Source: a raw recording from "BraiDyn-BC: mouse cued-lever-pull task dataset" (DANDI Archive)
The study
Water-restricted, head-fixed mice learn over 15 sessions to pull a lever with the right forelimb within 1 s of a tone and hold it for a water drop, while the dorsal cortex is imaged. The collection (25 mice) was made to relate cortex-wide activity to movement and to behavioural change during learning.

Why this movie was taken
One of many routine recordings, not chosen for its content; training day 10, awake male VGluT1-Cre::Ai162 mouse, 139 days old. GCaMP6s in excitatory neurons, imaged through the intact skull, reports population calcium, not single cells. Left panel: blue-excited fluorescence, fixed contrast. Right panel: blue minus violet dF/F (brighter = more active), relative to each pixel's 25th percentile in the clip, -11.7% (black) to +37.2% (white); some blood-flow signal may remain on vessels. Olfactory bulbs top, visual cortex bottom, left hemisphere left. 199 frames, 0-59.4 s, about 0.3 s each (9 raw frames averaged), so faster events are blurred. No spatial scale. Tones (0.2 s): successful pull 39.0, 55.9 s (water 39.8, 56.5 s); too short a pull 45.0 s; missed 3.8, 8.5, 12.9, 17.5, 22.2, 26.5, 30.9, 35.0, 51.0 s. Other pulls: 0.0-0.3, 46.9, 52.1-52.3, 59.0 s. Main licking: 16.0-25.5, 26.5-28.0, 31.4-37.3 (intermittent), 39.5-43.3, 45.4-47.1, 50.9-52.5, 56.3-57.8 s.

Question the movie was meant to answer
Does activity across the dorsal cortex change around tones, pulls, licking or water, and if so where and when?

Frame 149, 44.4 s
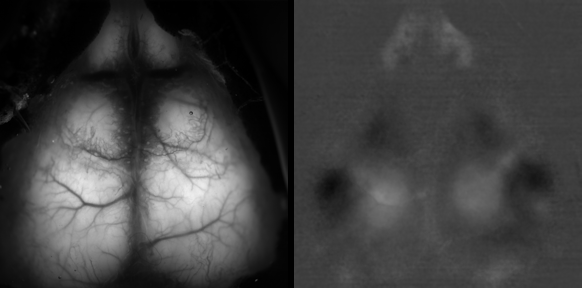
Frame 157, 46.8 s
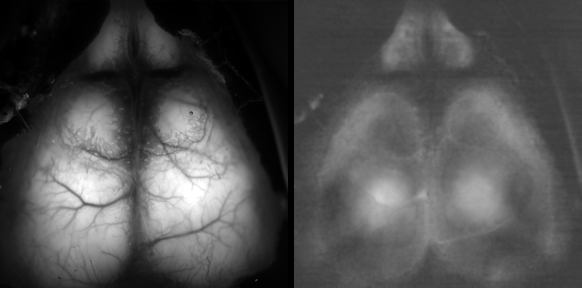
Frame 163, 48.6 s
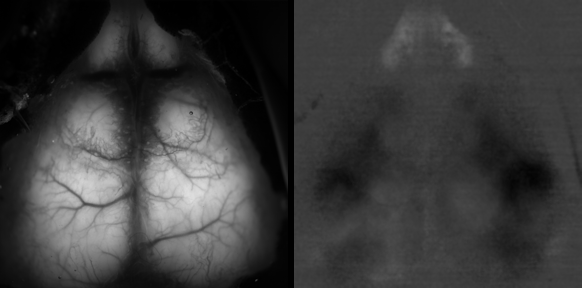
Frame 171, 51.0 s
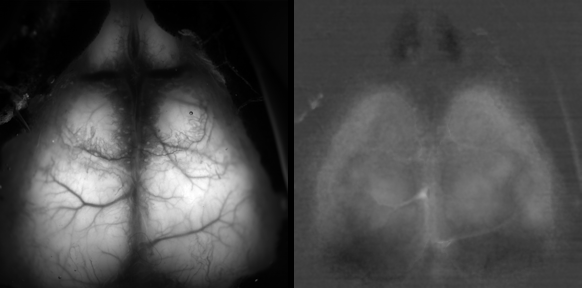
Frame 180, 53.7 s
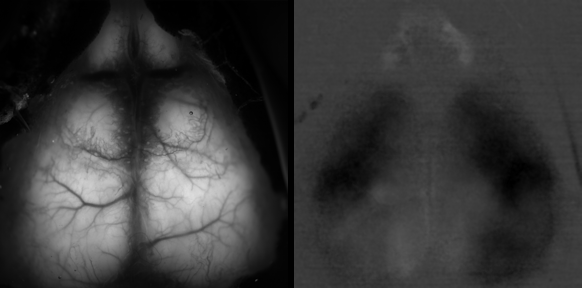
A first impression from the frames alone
A small focus contralateral to the pulling limb recurs at nearly one spot around four pulls. Seen in the close-ups: a compact bright focus or lobe lies at nearly the same left position at 45.6 s (pull after the 45.0 s tone), 47.4 s (pull 46.9 s), 52.5 s (pull 52.1 s) and 57.6 s (lever held). At 45.6 and 57.6 s a darker gap partly separates it from the larger medial patch. The notes call the left bias inconsistent because they compare broad territories. Inference: this may be the right-forepaw sensorimotor representation, hidden by bilateral posture activity. The right parietal patch also extends laterally at 57.6 s, and a surface vessel runs nearby.

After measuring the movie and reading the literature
A small left-cortex spot during movement bouts
In one recording of one mouse a small spot on the left side of the cortex, opposite the pulling paw, was bright during 4 of 6 lever pulls, but its timing was loose, the pattern did not hold on two other days, and blood-flow changes contribute to it, so it cannot be called a paw area.

The lever is pulled with the right paw, so limb-related cortex is expected on the left. What would identify this spot as that cortex, forepaw stimulation or an atlas transform, is missing, and tests for repetition mostly came out against it.

The spot exists. A local maximum keeps one site, x 60-63, y 174-179, through most of the bouts near 45, 52 and 57 s, up to 3.8% dF/F above vessel-free surround. The image moves at most 0.1 px, and licking without pulling does not produce it.

It follows bouts more than pulls. It is bright in 4 of 6 pulls but rises with only 2 of 6. After the 39.4 s pull it appears once the lever is released; it starts 1.4 s before the 52.1 s pull and is missing at 59.0 s. At 47.4 s it is a shoulder of the larger patch, and at 57-58 s the mirrored right site is as bright.

Some measurements favour the first reader. The best left spot beats the best right one in 6 of 6 pulls, in windows centred on the left spot, and the pull effect holds in a null restricted to the last third (p=0.016). On day 2 the mirror-point difference is larger around pulls. But with the best-of-window comparison, the left wins only 7 of 15 pulls on day 2 and 4 of 7 on day 9, where no pull reaches threshold. In three movies from two other mice the left wins 5 of 10, 4 of 13 and 0 of 4.

Blood flow contributes. A vein branch runs just behind the spot. About half or more of the contrast at 45.6 and 56.7 s comes from the inferred violet signal, none at 52.5 s. With no violet subtraction, 3 of 6 pulls still qualify, so the spot is not purely vascular. Adding patch and vein to a regression removes the pull effect (0.43 to 0.09), but those predictors share movement with it.

The likeliest account (inference) is a fixed corner of a bilateral sensorimotor territory, engaged in movement bouts and sharpened by imperfect correction. Forepaw, anterior whisker and neighbouring cortex remain possible. The source paper describes pull-related upper-limb somatosensory and motor activity, and contralateral forelimb S1 activation or a modest contralateral bias on bilateral activity is published. Even the favourable reading is expected biology, so interest is low. The useful test is whole-session blue and violet data at this site, aligned to all pulls and tracked paws.

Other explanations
1. Right-forepaw primary sensorimotor representation (first reader), about 30%. For: 6 of 6 pulls left-above-right and restricted p=0.016; pull windows exceed others by +1.22 left-minus-mirror (p=0.006); lick-only bouts lack the spot; on day 2 the fixed mirror-point difference is +0.69 (0 of 180 shifts) and contrast rises >1 in 7 of 15 pulls. Against: rise at only 2 of 6 pulls here, onsets from 1.4 s before to about 2 s after, none at 59.0 s; day 2 only 2 of 15 pulls reach 1.5; day 9 0 of 7, opposite sign (-0.33, p=0.72). The decisive tests, forepaw stimulation, atlas transform and whole-session alignment to tracked paws, could not be run.
2. Mainly residual blood-flow signal beside the vein, about 15%. For: inferred violet contrast -1.8 to -2.2 at 45.6 and 56.7 s; correlation with vein 0.59. Against: no vessel in the core; with no violet subtraction at all, 3 of 6 pulls still reach 1.5 and 3 of 6 rise; 4.7 % in blue at 52.5 s.
3. Image motion or bleaching: excluded as main cause (<=0.1 px, transient signal).

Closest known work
Nearest: PMC12307678 (passages opened), same dataset, pull-related SSpul/MOp activity; no focus or asymmetry in the text read. PMC13485463 (passages opened): fMRI of unilateral forepaw force, bilateral sensorimotor activation with modest contralateral bias; same pattern, different method. PMC10097678 (passages opened): wide-field imaging of passive forelimb displacement, contralateral forelimb S1 extending to M1; mapped and trial-averaged. PMC9833054 (passages opened): wide-field GCaMP in water reaching, both hemispheres active. PMC12370711 and PMC10601372 seen in searches, not opened. Left as new: only the single-session small spot, whose identity is untested.

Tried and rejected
Pull-triggered left-minus-right maps: broad left bias, no isolated focus here; edge- and vessel-shaped asymmetries elsewhere. Single mirror-point subtraction is fragile (midline 136 or 137 px; homologues may be displaced), so best-of-window comparison was added. A free right-side search found equal contrast at (192,188), 2.66 v 2.60, but on the edge of the right medial patch. Varying the violet weight from 0 to 1.2 changes blue-channel-dependent peaks (56.7 s: 1.2 to 3.4) but not the 52.5 s peak (4.7 to 3.6). My first impression that other mice had no such spot was too strong; weak left maxima exist without side dominance. Projection and excerpting: 9-frame averaging blurs onset by about 0.3 s, too little to explain leads and lags of 1-2 s; subtraction of violet without per-pixel regression can sharpen the spot; the 59 s excerpt holds only 6 assessable pulls in its last third. Searches on intracranial pressure and hemodynamic correction gave no direct match.

